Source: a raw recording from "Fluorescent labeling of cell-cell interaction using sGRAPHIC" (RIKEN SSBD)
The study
SGRAPHIC is a split-GFP system for labelling the neighbours of cancer cells. Cancer cells secrete a C-terminal GFP fragment that can join a GPI-anchored N-terminal fragment on tissue-resident cells. Three mouse co-cultures were filmed, pairing MC-38 or E0771 cancer cells with NIH3T3 fibroblasts or AML12 hepatocytes.

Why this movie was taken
It is the co-culture of MC-38 colon cancer cells (sC-GR) and NIH3T3 fibroblasts (N-GR), mixed 1:1. Blue: H2B-Azurite, MC-38 nuclei. Red: H2B-mCherry, NIH3T3 nuclei. Green: reconstituted GFP, designed to fluoresce only where the two fragments join. Cell bodies have no separate marker. Live confocal imaging in a stage-top CO2 incubator; one panel, 175 frames, 10 min apart per the archive (no time stamps in the files), 0 to 29 h after imaging began. Scale about 0.45 µm per pixel (inferred), so the field is about 228 µm wide. The delay between mixing and the first frame is unknown; no stimulus is recorded. Single plane or projection is not recorded. Frames were lightly smoothed, with fixed contrast per channel and gamma 0.8; the brightest areas are saturated. No registration or bleach correction. Brightness cannot be compared between movies.

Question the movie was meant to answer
When and where, if at all, does reconstituted GFP signal appear in the co-culture, and how do the two cell types behave over the recording?

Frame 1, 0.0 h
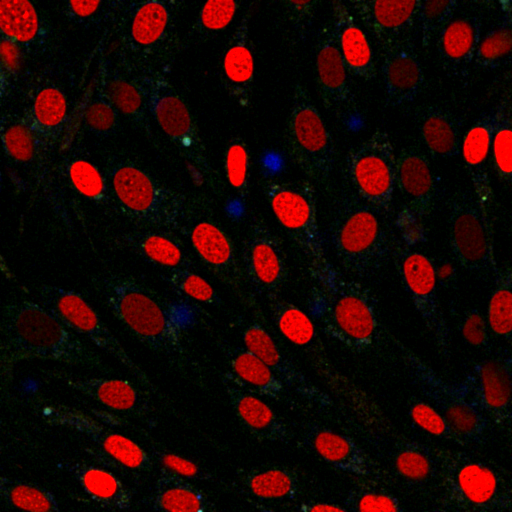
Two mouse cell types share this dish, and the assay asks when cancer cells mark their neighbours. MC-38 colon cancer cells secrete one GFP fragment, while NIH3T3 fibroblasts hold the complementary fragment on the outer face of their plasma membrane through a GPI anchor. Neither piece fluoresces alone. Where secreted fragment reaches a fibroblast, the halves should join and the chromophore mature, so signal should appear on fibroblast surfaces and perhaps later in their endocytic compartments, strongest near MC-38 cells if the fragment stays local.

At the start, the fibroblasts already form a nearly continuous layer: their H2B-mCherry nuclei are smooth interphase ovals, many tilted along a shared axis, as expected of spread, mutually aligned cells. Their unequal brightness probably reflects variable reporter expression and focal depth. Only about half a dozen MC-38 nuclei are detectable, far fewer than a 1:1 mix predicts. These H2B-Azurite nuclei are small, round and blurred, so the cancer cells are probably still rounded on top of the layer, with others out of focus or unattached.

No fibroblast has a GFP-outlined surface, even beside MC-38 nuclei. The faint perinuclear specks and few brighter granules also appear in other channels, which suggests autofluorescent lysosomes or debris. Labelling has not detectably begun.

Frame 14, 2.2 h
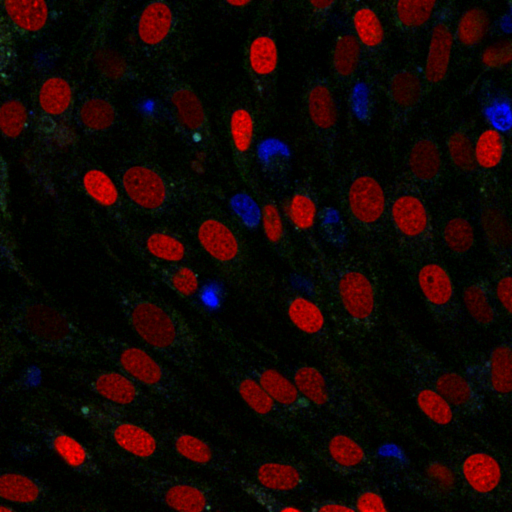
The MC-38 cells are settling into the fibroblast layer. About a dozen H2B-Azurite nuclei are now detectable, up from half a dozen, and several have become larger and sharper. Their timing differs: one in the central group became oval by about 1 h, while its neighbour stayed compact until nearly 2 h and is now crescent-shaped. Fibroblast nuclei dim by roughly 30% over the same time, so bleaching or a small focus change may contribute, but neither alone would explain this staggered reshaping while most fibroblast nuclei stay sharp. More likely, each cancer cell adheres, flattens and pushes between fibroblasts on its own schedule, which supports the earlier guess that many began above the plane. The crescent may be a nucleus indented by crowded cytoplasm, although early damage is possible.

The fibroblasts yield locally: beside arriving MC-38 cells, a few nuclei shift, narrow or partly leave focus, while the aligned layer persists.

No fibroblast surface is clearly outlined by reconstituted GFP, even beside these cells. The GFP-channel signal has crept up by about 15% since 1.3 h, which may be the first trace of joining or only a background change. Proximity has come first; secretion, fragment joining and chromophore maturation may still be limiting.

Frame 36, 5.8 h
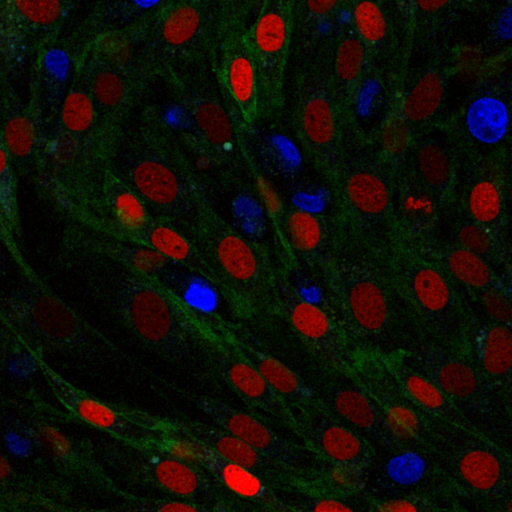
Fibroblasts are now being labelled. Reconstituted GFP begins as faint lines along cell edges from about 2.5 h, is clear by 4.7 h and keeps strengthening. It traces fibroblast margins and long processes, as expected for a GPI-anchored acceptor that has captured secreted fragment. The gradual rise probably combines accumulating fragment with chromophore maturation; in a related contact-dependent version of the system, signal was first seen 5 h after contact and then rose for a day (PMC7468259).

Labelling does not simply follow proximity. Two upper-central fibroblasts are strongly outlined, and cells well away from visible MC-38 nuclei also glow: average signal does not fall with distance out to about 60 µm. Yet a broad territory around dim H2B-mCherry nuclei stays dark close to a bright MC-38 nucleus. Fragment probably spreads through the medium, with variable N-GR levels also setting brightness, though unseen MC-38 cells could contribute.

MC-38 cells keep spreading: the earlier crescent nucleus became oval, making damage less likely, and another is now large with visible nucleoli. The fibroblasts remain active: one, at lower left, migrated outward and then reversed, and another has condensed chromosomes, entering mitosis.

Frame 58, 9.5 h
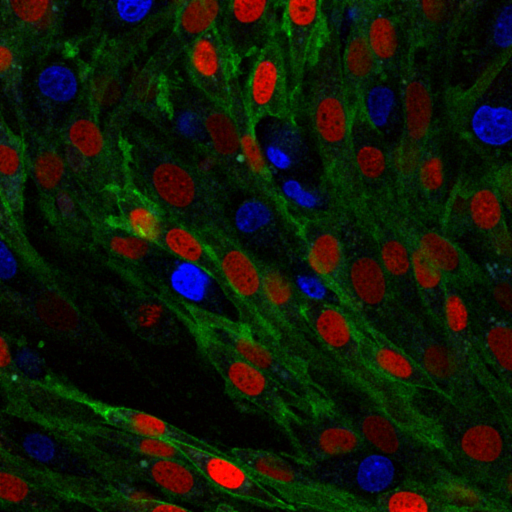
Labelling now spreads across most of the fibroblast layer and is still rising steadily, so joined GFP is probably accumulating faster than it is lost. It fills broad sheets as well as margins, and the ragged bright edges are probably ruffling or retracting lamellae, where folded membrane concentrates the GPI-anchored signal.

MC-38 cell bodies stay dark: unlabelled pockets surround several H2B-Azurite nuclei, and labelled fibroblast edges contour one in the upper centre. This fits an acceptor carried only by fibroblasts. The brightest central MC-38 cell borders both strongly labelled fibroblasts and the persistent dark territory, so low N-GR there seems likelier than lack of fragment. Across the layer, brighter H2B-mCherry nuclei also tend to sit in brighter GFP; in related constructs the nuclear marker is made together with the N-terminal fragment (PMC7468259), although focal depth could affect both. The territory is not dead: one of its dim nuclei condenses by 9.0 h and forms a rough metaphase plate by 9.3 h.

The fibroblast caught in mitosis at 5.8 h separated its chromosomes by 6.8 h. Its neighbour followed by 7.3 h, and small interphase daughter nuclei have re-formed. Near the upper edge, two compact H2B-Azurite bodies about 11 µm apart sharpen at 6.0 h and fade by 8.2 h, either daughters above the layer or condensed nuclei of dying cells. The upper-left MC-38 nucleus has enlarged and rounded out, consistent with continued spreading.

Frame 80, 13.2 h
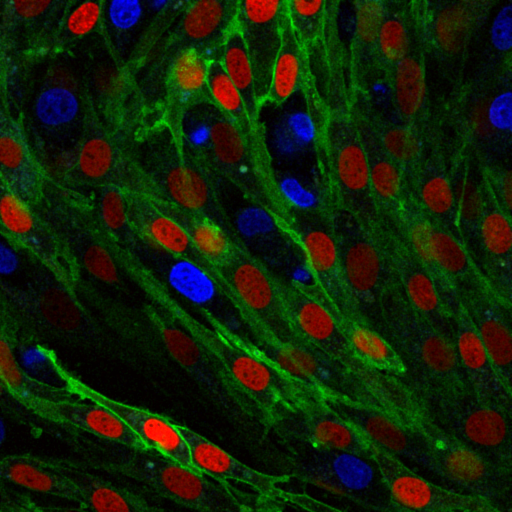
Fibroblast labelling keeps building while the layer rearranges. Reconstituted GFP now sharply outlines neighbouring cells, so joined fragment is still accumulating on their membranes. Grainy patches beside or over several H2B-mCherry nuclei may be internalised GFP, though overlying membrane could look the same.

The dim fibroblast in mitosis at 9.5 h divided: its chromosomes part at 9.7 h, and the two daughter nuclei have since moved to roughly 50 µm apart. Much of their territory remains dark after division, which still favours low N-GR over poor health.

Fibroblasts slide along their shared axis: at lower left, two nuclei pass each other in opposite directions near 11.3 h. Another, squeezed against the central MC-38 cell, travels upward by about 11 h, and labelled processes border that cell's unlabelled pocket.

MC-38 cells diverge. This one's compact nucleus becomes large and bent before partly resolving into an oval, while three others shrink to small spots, through rounding, loss of focus or possibly death. None visibly divides.

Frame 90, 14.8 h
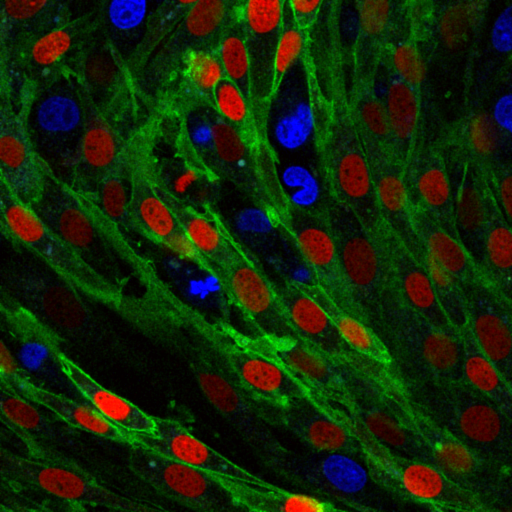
The most strongly labelled MC-38 cell has entered mitosis, the first cancer-cell mitosis clearly resolved here. Its H2B-Azurite chromatin is coarsely textured at 14.0 h, forms a ragged ring by 14.3 h and gathers into an irregular cluster by 14.8 h, consistent with prometaphase chromosomes congressing; they have not separated. A fibroblast in the upper centre also condenses, from a dim oval into a short bar within a dark pocket, probably a metaphase plate in a rounded cell, although death is not excluded.

At lower left, a brightly outlined fibroblast migrates toward an MC-38 cell. Its nucleus advances about 25 µm while its rear retracts and rounds, and a labelled lamella, probably its own, appears beyond the front. That MC-38 nucleus looks larger and rounder again, making death less likely there.

The dark territory narrows as labelled lamellae spread in from neighbouring fibroblasts, rather than its own cells clearly brightening. Another central MC-38 nucleus becomes deeply notched, probably by mechanical deformation.

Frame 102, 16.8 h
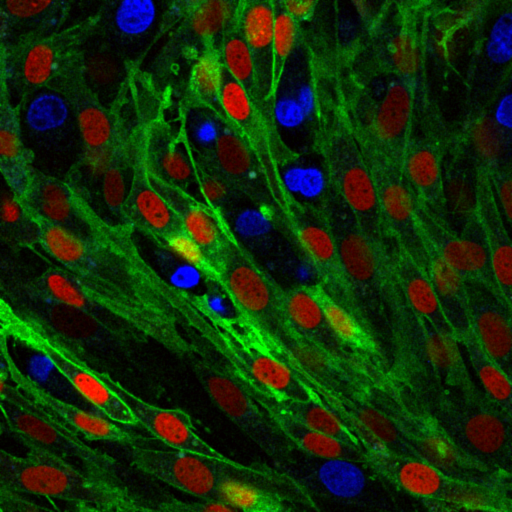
Both dividing cells have separated their chromosomes. The MC-38 cell's H2B-Azurite chromatin is still one ragged cluster at 15.2 h but two masses by 15.5 h, about an hour after the ring stage. By 16.8 h they lie about 19 µm apart along the fibroblast axis. One is a smooth, re-expanding nucleus; its sister stays smaller, perhaps partly out of focus, though unequal segregation is possible. The upper-central fibroblast's bar gives way to two small H2B-mCherry nuclei, confirming metaphase rather than death.

Neighbouring fibroblasts stay in place, and labelled membrane beside the smaller MC-38 daughter becomes bright and frilly, probably ruffled lamellae, while both daughters remain in unlabelled pockets. At lower left, the migrating fibroblast advances another 12 µm, and labelled processes now flank the MC-38 cell on both sides.

Labelled lamellae keep narrowing the dark territory. A sharp fibroblast nucleus reaches its edge, covering about 15 µm in the last 20 min. The notched MC-38 nucleus opens into two lobes by 16.5 h without chromatin condensation, favouring deformation over mitosis.

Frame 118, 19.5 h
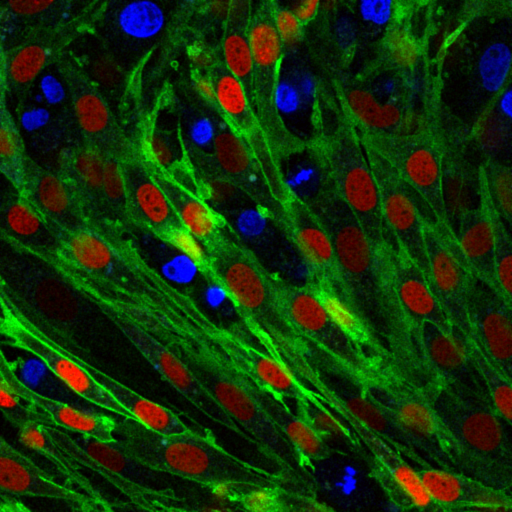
The MC-38 cells are now proliferating inside the fibroblast layer. The upper-left H2B-Azurite nucleus turns granular by 17.3 h, condenses by 17.7 h and splits into two sets by 18.2 h; the daughters now lie about 15 µm apart, with a chromatin speck nearby that may be a lagging fragment. The notched central nucleus condenses by 18.7 h and forms a plate by 19.0 h, so its lobing did not prevent mitosis. A third, near the lower edge, is granular at 19.0 h and probably in prometaphase now. All remain unlabelled. The smaller earlier daughter has grown and rounded, weakening unequal segregation.

A weakly outlined fibroblast moves along the dark territory, its nucleus covering about 60 µm, half of it by 17.3 h, then nearly stopping after 18.2 h. Its labelled trailing process stays thin, again suggesting low N-GR.

In the upper centre, another fibroblast probably divides. Its large nucleus turns granular by 17.3 h and its chromatin clumps at 17.7 h as the GFP-outlined cell rounds up among labelled vesicles. One compact mass stays in view from 18.3 h and fades, but by 19.3 h a second faint nucleus lies about 14 µm away, and by 19.5 h the first is re-expanding. The separation itself was out of plane, yet two recovering nuclei fit mitosis better than death.

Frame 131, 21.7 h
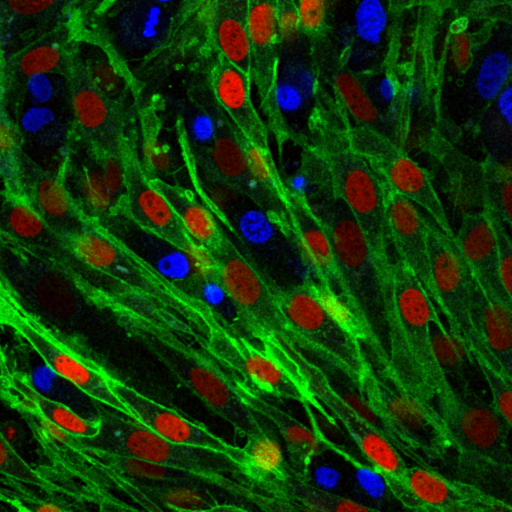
The MC-38 cells continue to divide within the layer, still in unlabelled pockets. The notched central cell separates its chromosomes by 19.8 h, but its daughters then mostly leave focus and only one small nucleus is clear now, so that division's outcome is uncertain. The cell near the lower edge has two chromatin masses by 20.2 h, which re-form as nuclei about 20 µm apart. Another cell, with a large nucleus at the upper edge, is condensed and ragged at 21.0 h and forms a plate by 21.3 h that has not separated.

Fibroblasts remodel around them. One re-formed nucleus of the upper-central fibroblast persists and slides about 40 µm along the shared axis, confirming that this cell survived. A strongly labelled process extends toward the lower daughters, reaching their pocket by about 20.7 h, and then forks there, probably exploring space freed as the dividing cell changed shape.

The weakly outlined migrant rounds up at 20.2 h as its nucleus shortens to a bar and fades from the plane; detachment, death or mitosis remain possible. Another dim fibroblast shifts about 12 µm into the space, while the brightly labelled border cell unfurls a frilly lamella toward the dark territory by 21.3 h. The dim nucleus there persists, its surroundings still largely dark.

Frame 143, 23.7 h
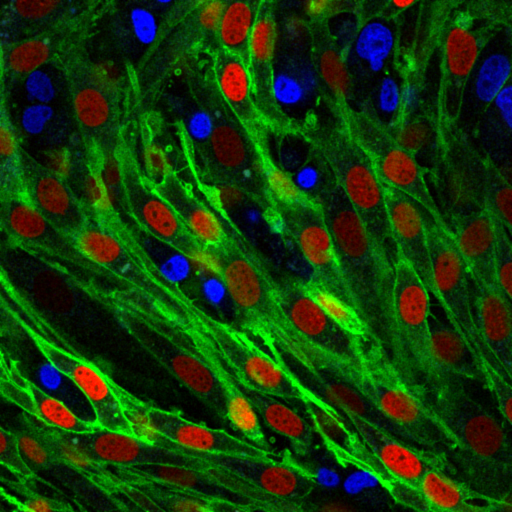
The fibroblast layer is remodelling more than its labelling is increasing. Overall reconstituted GFP rises only about 4% in these 2 h, and the strongest local brightening follows membrane movement: the border cell throws up dense ruffles at 22.3-22.7 h that flatten by 23.7 h, probably folding labelled membrane rather than joining new fragment. The dark territory persists.

Below it, a rounded fibroblast with granular GFP over its nucleus elongates by 23.0 h and wedges between neighbours, its nucleus advancing about 20 µm. At lower left, the two fibroblasts flanking the MC-38 cell slide in opposite directions along their axis, while labelled processes continue to enclose its unlabelled pocket.

The MC-38 cell in metaphase at the upper edge divides: by 21.8 h its plate gives way to a compact mass, and the faint H2B-Azurite haze of the rounded cell splits into two bodies, as expected at cytokinesis. The mass becomes an oval nucleus, while its sister's chromatin is probably out of plane. A central H2B-Azurite nucleus, coarsely textured at 22.0 h, almost vanishes by 22.3 h and returns only as small spots. It probably condensed and rounded out of the plane for mitosis, although death remains possible.

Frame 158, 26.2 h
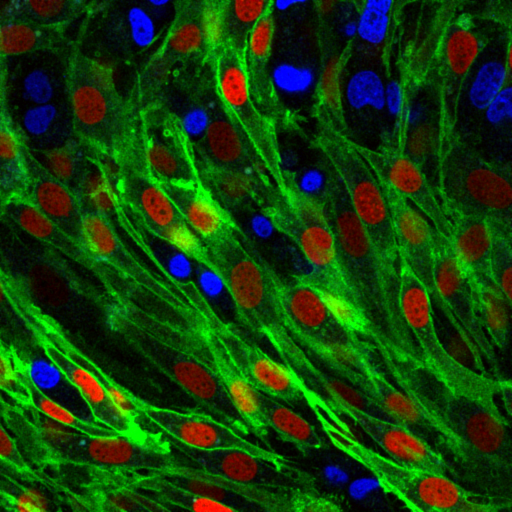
Two MC-38 cells are moving through a corridor between fibroblasts while most of the others stay within a few micrometres of where they were. In the upper right, a notched H2B-Azurite nucleus advances steadily about 20 µm along the fibroblast axis, and another enters behind it from about 25.0 h, suggesting that both cells use the same unlabelled gap. A nearby, very bright MC-38 nucleus becomes crescent-shaped by 24.5 h and then broad and bilobed without separating, so deformation is likelier than division, although saturation hides chromatin texture.

In the centre, the faint spot left after the apparent mitosis sharpens by 24.0 h into a small, smooth nucleus that persists. This weakens the case for death, but its sister cannot be identified with confidence.

Fibroblasts keep remodelling under strong labelling. At lower left, the flanking nuclei narrow beside the enlarging MC-38 nucleus, while membrane at the pocket's far end piles into a dense, bright ruffle. On the right, a labelled lamella spreads into a broad sheet by 26.2 h. Labelling rises by about another 8%, and the dimmer and middling areas rise too, so joined GFP is probably still accumulating in addition to local folding and overlap of membrane. Much of the dark territory persists.

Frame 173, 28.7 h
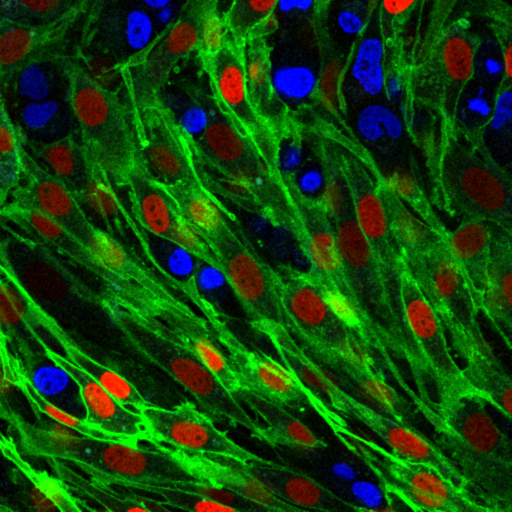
Both cell types are still dividing as the recording nears its end. At the right edge, an MC-38 nucleus becomes granular by 27.3 h, forms an irregular prometaphase cluster by 27.8 h and a plate by 28.3 h. By 28.7 h, anaphase has parted the H2B-Azurite chromatin by about 18 µm; strands projecting from one set toward its sister may be lagging chromosomes. In the upper centre, a fibroblast condenses by 27.8 h, separates two compact H2B-mCherry masses by 28.3 h, and leaves two faint, probably daughter, nuclei.

The same two upper-right MC-38 cells keep moving, the leading notched nucleus by about 15 µm and its follower by about 20 µm, between labelled fibroblast borders; apart from the dividing cell, other MC-38 nuclei shift less than 4 µm. One small central MC-38 nucleus fades, through focus loss or death.

At lower left, two fibroblast nuclei slide side by side and the dense ruffle loosens into thin strands. Another fibroblast travels steadily about 22 µm along the shared axis. Labelled lamellae encroach further on the dark territory, but MC-38 pockets remain unlabelled, consistent with acceptor-bearing fibroblasts alone displaying joined GFP.

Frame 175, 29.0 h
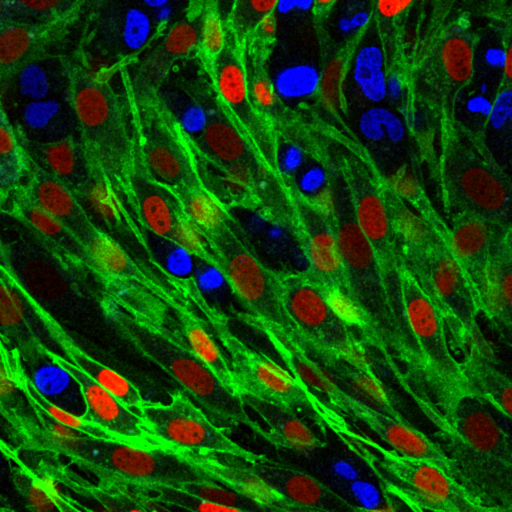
The right-edge MC-38 cell is completing chromosome segregation. Its ragged anaphase sets compact into two smoother H2B-Azurite masses about 23 µm apart, consistent with telophase. A small speck stays between them, supporting the earlier suspicion of lagging chromatin, which could end up in a micronucleus. In the upper centre, one probable daughter of the divided fibroblast sharpens into a small nucleus, now about 30 µm from its likely sister, as expected when daughters flatten back into the layer.

In the centre, a faint MC-38 nucleus beside the surviving daughter of the notched cell brightens into focus. It lies where the second chromatin set went after the 19.8 h anaphase, so it is probably the missing sister, and that division probably gave two viable cells. A spot also reappears in a nearby unlabelled pocket, so focus explains at least some of the fading there.

At lower left, labelled fibroblast membrane changes from an open web into an elongated bundle within 20 min, probably by retraction and sliding of processes. A small gap opens in the right-hand sheet.

The recording ends with reconstituted GFP spread widely but unequally over the fibroblasts, while MC-38 pockets and much of the dark territory remain unlabelled.

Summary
MC-38 cells secrete one GFP fragment, and NIH3T3 fibroblasts display its partner on a GPI anchor, so joined GFP marks fibroblast membrane that has captured fragment. At 0 h the fibroblasts form an aligned, unlabelled layer with few MC-38 nuclei in view. By 2.2 h more H2B-Azurite nuclei are visible, probably because the cancer cells are settling and spreading between fibroblasts. Labelling appears as faint edges from about 2.5 h, is clear by 4.7 h and covers most of the layer by 9.5 h. It then keeps building to the end, by about another sixth between 23.7 and 29.0 h, while ruffling and overlap of labelled membrane add local bright patches.

Fibroblasts slide along their shared axis, retract and extend lamellae, and divide from about 6 h to 28 h. The first clearly resolved MC-38 mitosis begins near 14 h. Others follow at about 17-22 h and 27-29 h, and daughters stay in unlabelled pockets. Late on, two MC-38 cells move between fibroblasts while most others stay in place.

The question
The movie answers this partly. It shows when signal appears: no outlined fibroblasts at 0 or 2.2 h (only a slight rise in background-level signal by 2.2 h), faint edges from about 2.5 h, clear by 4.7 h, widespread at 9.5 h and still increasing at 29.0 h. Its location is also clear: fibroblast margins, processes and sheets, while MC-38 pockets stay dark (9.5-29.0 h). Both cell types move and divide, and MC-38 cells occupy spaces within the layer. The companion E0771 co-culture brightens over a similar time course.

It does not show that label marks only touching neighbours. Average signal does not fall with distance from visible MC-38 nuclei out to about 60 µm, while some close fibroblasts stay dark. MC-38 bodies are unmarked, cells may lie out of plane, mixing time is unknown, and no fibroblast-only control is shown.

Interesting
1. Fibroblasts with dim H2B-mCherry nuclei stay largely unlabelled near a bright MC-38 cell, yet one divides at about 10 h. Through most of the recording, brighter H2B-mCherry goes with brighter surrounding GFP, and in related constructs that marker is made together with the N-terminal fragment (PMC7468259). They probably display little N-GR, perhaps through silencing or low expression (moderately confident; focal depth could affect both signals). Staining surface N-GR, or adding purified C-terminal fragment, would separate this from poor fragment access.

2. MC-38 nuclei become notched, crescent-shaped or bilobed without dividing, and the notched central one later enters mitosis at 18.7 h and probably leaves two daughters. Deformation by crowded fibroblasts or the cell's own cytoskeleton is likely, but its source is uncertain. MC-38 cells cultured alone, actomyosin inhibition and lamin A/C staining would test this; membrane-labelled MC-38 cells would also show whether fibroblast borders guide the two late-moving cells.

3. Chromatin specks accompany MC-38 divisions at about 18 h and 28.7-29.0 h. Lagging chromosomes could reflect chromosomal instability, crowding or light damage (low confidence, two cases). Higher-resolution imaging with a centromere marker, with and without fibroblasts and at lower light dose, would distinguish them.

